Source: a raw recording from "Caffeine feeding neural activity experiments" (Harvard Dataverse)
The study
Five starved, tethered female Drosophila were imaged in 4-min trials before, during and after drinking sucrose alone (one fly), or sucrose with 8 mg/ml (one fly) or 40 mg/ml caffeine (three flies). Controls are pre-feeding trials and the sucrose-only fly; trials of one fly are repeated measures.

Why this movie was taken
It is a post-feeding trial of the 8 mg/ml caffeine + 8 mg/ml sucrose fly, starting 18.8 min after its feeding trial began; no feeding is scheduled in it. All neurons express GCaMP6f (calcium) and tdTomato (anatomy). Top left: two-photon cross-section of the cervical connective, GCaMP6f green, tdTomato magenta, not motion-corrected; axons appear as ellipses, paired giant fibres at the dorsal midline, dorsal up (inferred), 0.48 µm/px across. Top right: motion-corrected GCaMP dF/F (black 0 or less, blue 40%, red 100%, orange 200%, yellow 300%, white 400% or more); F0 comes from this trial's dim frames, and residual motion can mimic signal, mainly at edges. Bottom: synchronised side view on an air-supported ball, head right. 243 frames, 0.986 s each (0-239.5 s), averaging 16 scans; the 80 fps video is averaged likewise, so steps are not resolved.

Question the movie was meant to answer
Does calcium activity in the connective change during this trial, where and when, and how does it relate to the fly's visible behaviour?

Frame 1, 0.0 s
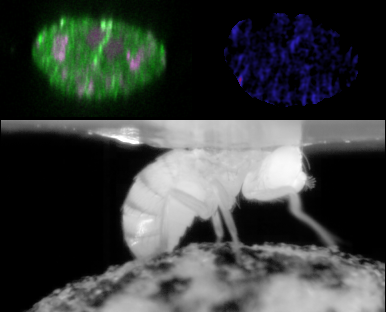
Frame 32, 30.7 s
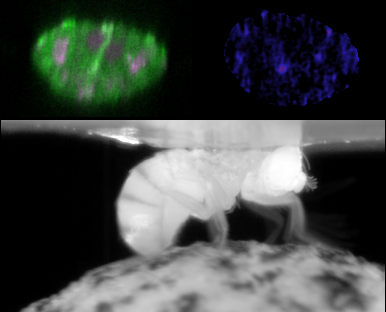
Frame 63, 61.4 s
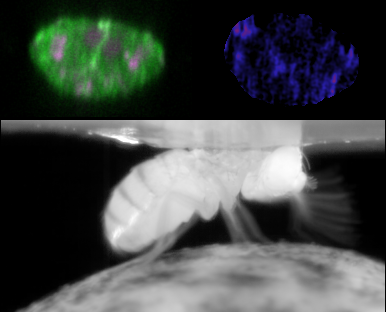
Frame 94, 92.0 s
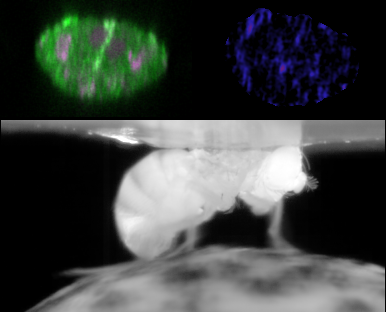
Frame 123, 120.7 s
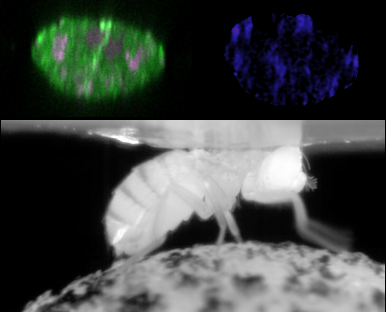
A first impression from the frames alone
Locomotion-linked axons stay silent during one type of ball driving, when the proboscis is out and the forelegs reach down. Seen: the cluster exceeds 50% in about three-quarters of driving frames and in none with the ball still. It is nearly silent at 8.9-13.9 s and 113.8-114.8 s, and about one second late at the onsets near 133.6, 214.8 and 227.6 s. In 12 of the 13 driving frames below 25%, the proboscis is out and the forelegs reach down instead of folding beneath the head. The silence at 8.9-13.9 s lasts about five seconds, too long for GCaMP6f rise time to explain. The responses at 174.2 and 178.1 s show that the cluster can also rise within the same one-second frame as driving. Inference: the cluster may report a particular gait, walking direction (for example forward versus backward or pushing) or foreleg load, instead of walking in general. This would split 'walking' into two states at the level of neck axons.

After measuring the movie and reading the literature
Neck axons fall silent in one ball-driving posture
In one fly, in two of two recordings, a small midline spot of nerve fibres in the neck is active when the fly moves its ball with a foreleg folded under the head and nearly silent when it moves the ball with the forelegs reaching down, usually with the mouthparts out.

A fly on a floating ball can drive it in more than one way. In this fly a small bundle at the ventral end of the midline streak is active in one way and nearly silent in another. It exceeds 50% in 70% of 118 driving frames and 0 of 96 still frames, yet is 10-21% throughout frames 10-15 and 3-7% in 116-117.

What could not be shown comes first. All positive evidence is from one fly: two of its trials, out of five movies examined. The other three movies were uninformative. Sideways shift of the connective, perhaps body twist in a turn, correlates with the signal at r=0.79 and 0.74, and still predicts it after posture is removed (partial 0.47 and 0.66). Turning was not measurable.

What holds: on shuffled, unlabelled crops I scored 35 of 35 silent frames as unfolded and 34 of 35 high-activity frames as folded. These are extremes, and the main-movie half was not fully blind. Posture predicts the signal in held-out blocks (r=0.84) and in the later movie (r=0.66; circular-shift maximum 0.20), and after tissue shift is removed (partial 0.56 and 0.52; null maxima 0.38 and 0.23). Blur is equal. Six silent frames of 35 lack a visible proboscis, so the forelegs are the better correlate, though the two go together.

Could processing have made this? The one-second averaging hides steps and short events and could blur a brief response, but not a six-frame silence. The dF/F map uses the authors' motion correction and a trial-based baseline; the uncorrected raw channels, registered separately, give the same result (r=0.99), with tdTomato changing 6% or less. The single optical section could still miss axons moving out of plane; the steady tdTomato argues against it, without excluding it.

Meaning: silence is not simply backward driving, since silent and active onsets both begin with the ball moving tailward; mid-bout readings are few and include headward ones. A slightly lower ball rim hints at pushing, but rim scatter is as large, and bout-end reversals also occur with the cluster quiet. The nearest known result is push-down signalling by dorsal moonwalker ascending neurons (PMC6197219), with related codes in PMC10076225. The source passages I read do not report the split. New, if it holds in other flies, is a ventral-midline signal that tells apart two driving postures. Foreleg load, turning and cell identity remain untested; the 80 fps video with ball tracking would decide.

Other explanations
1) Tissue motion artefact, 0.1. For: shift r 0.79 and 0.74; in the two-box regression shift dominates (0.83 and 0.87 against femur 0.17 and 0.27); no still frames exist at shifts above 3 px, where many active frames lie. Against: tdTomato changes 6% or less while GCaMP rises 65-95%; still frames at 1-3 px stay at 37% or less; at matched shift the femur measure still follows the ratio, r 0.58 and 0.60.
2) Turning or body twist, 0.3. The sideways shift fits it; yaw could not be recovered. Untested.
3) Forward versus backward, 0.1. Of 23 onsets, about 18 start with the ball top moving tailward, 1 headward (154) and 4 unclear; silent and active onsets alike. So silence is not simply backward walking. Against my reading: mid-bout readings are few and mixed: main frame 10 reads +154 px (headward, possibly aliased) and 116 -29; in the later movie, of 12 readable silent pairs 7 are tailward, 1 headward (+19) and 4 near zero.
4) Pushing. For: ball rim about 2-3 px lower in active than silent driving. Against: rim scatter is about as large, and the end-of-bout reversal (about 16 of 23 offsets) also occurs where the cluster is quiet (149, 154, 241) and is often only 8 px, so it may be ball settling.
5) Proboscis extension silences it, 0.05-0.1. Six of 35 silent frames show no proboscis yet are unfolded, but 29 of 35 do, so the two are closely linked.
6) Indicator lag: excluded for runs of 6 and 12 frames, not for the one-frame onset delays. 7) Speed: no blur difference, but blur is a coarse measure.

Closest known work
PMC6197219 (opened, keyword passages; Chen et al. 2018), the nearest: dorsal moonwalker ascending neurons, imaged in the same neck section, fire when flies push all six legs down on the ball, with bimodal anterior-posterior ball rotation. Same: a neck-axon signal tied to one way of acting on the ball. Different: identified cells; our spot is mid-ventral and unidentified, and push-down is not established here. PMC10076225 (opened, keyword passages; Chen et al. 2023): MANs encode pushing and backward walking, more weakly forward walking; foreleg ANs (SS42740) are active in walking, pushing and grooming; separate ANs encode proboscis extension. PMC9605690 (opened, keyword passages): walking DNs mostly dorsal, head-groom DNs include a medial-ventral pair; asks whether DN groups serve different locomotor modes, analysed as turning and speed. Left as new: a ventral-midline spot that is off in one foreleg posture and on in another during equally blurred ball driving, in one fly. PMC9411199 (source): opened, see above.

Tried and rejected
Mid-bout ball direction by frame-to-frame correlation: synthetic shift recovered exactly, but only 2 of 6 silent and 7 of 39 active pairs in the main movie, and 12 of 34 and 2 of 18 in the later one, were readable. Two-box proboscis/femur regression: weak, R2 0.21 and 0.16. The posture model checks still frames 'active' (134, 194-198) with the cluster at 0-2%, and 4 in the later movie: it is valid only for driving frames. Crops show them as foreleg waving or proboscis frames, not the folded posture. Transfer to the other flies failed. First rim measure too coarse. My earlier draft said every readable silent onset and 'pushing' at 0.4; onset 85 is unreadable and the offset counts made me lower pushing.

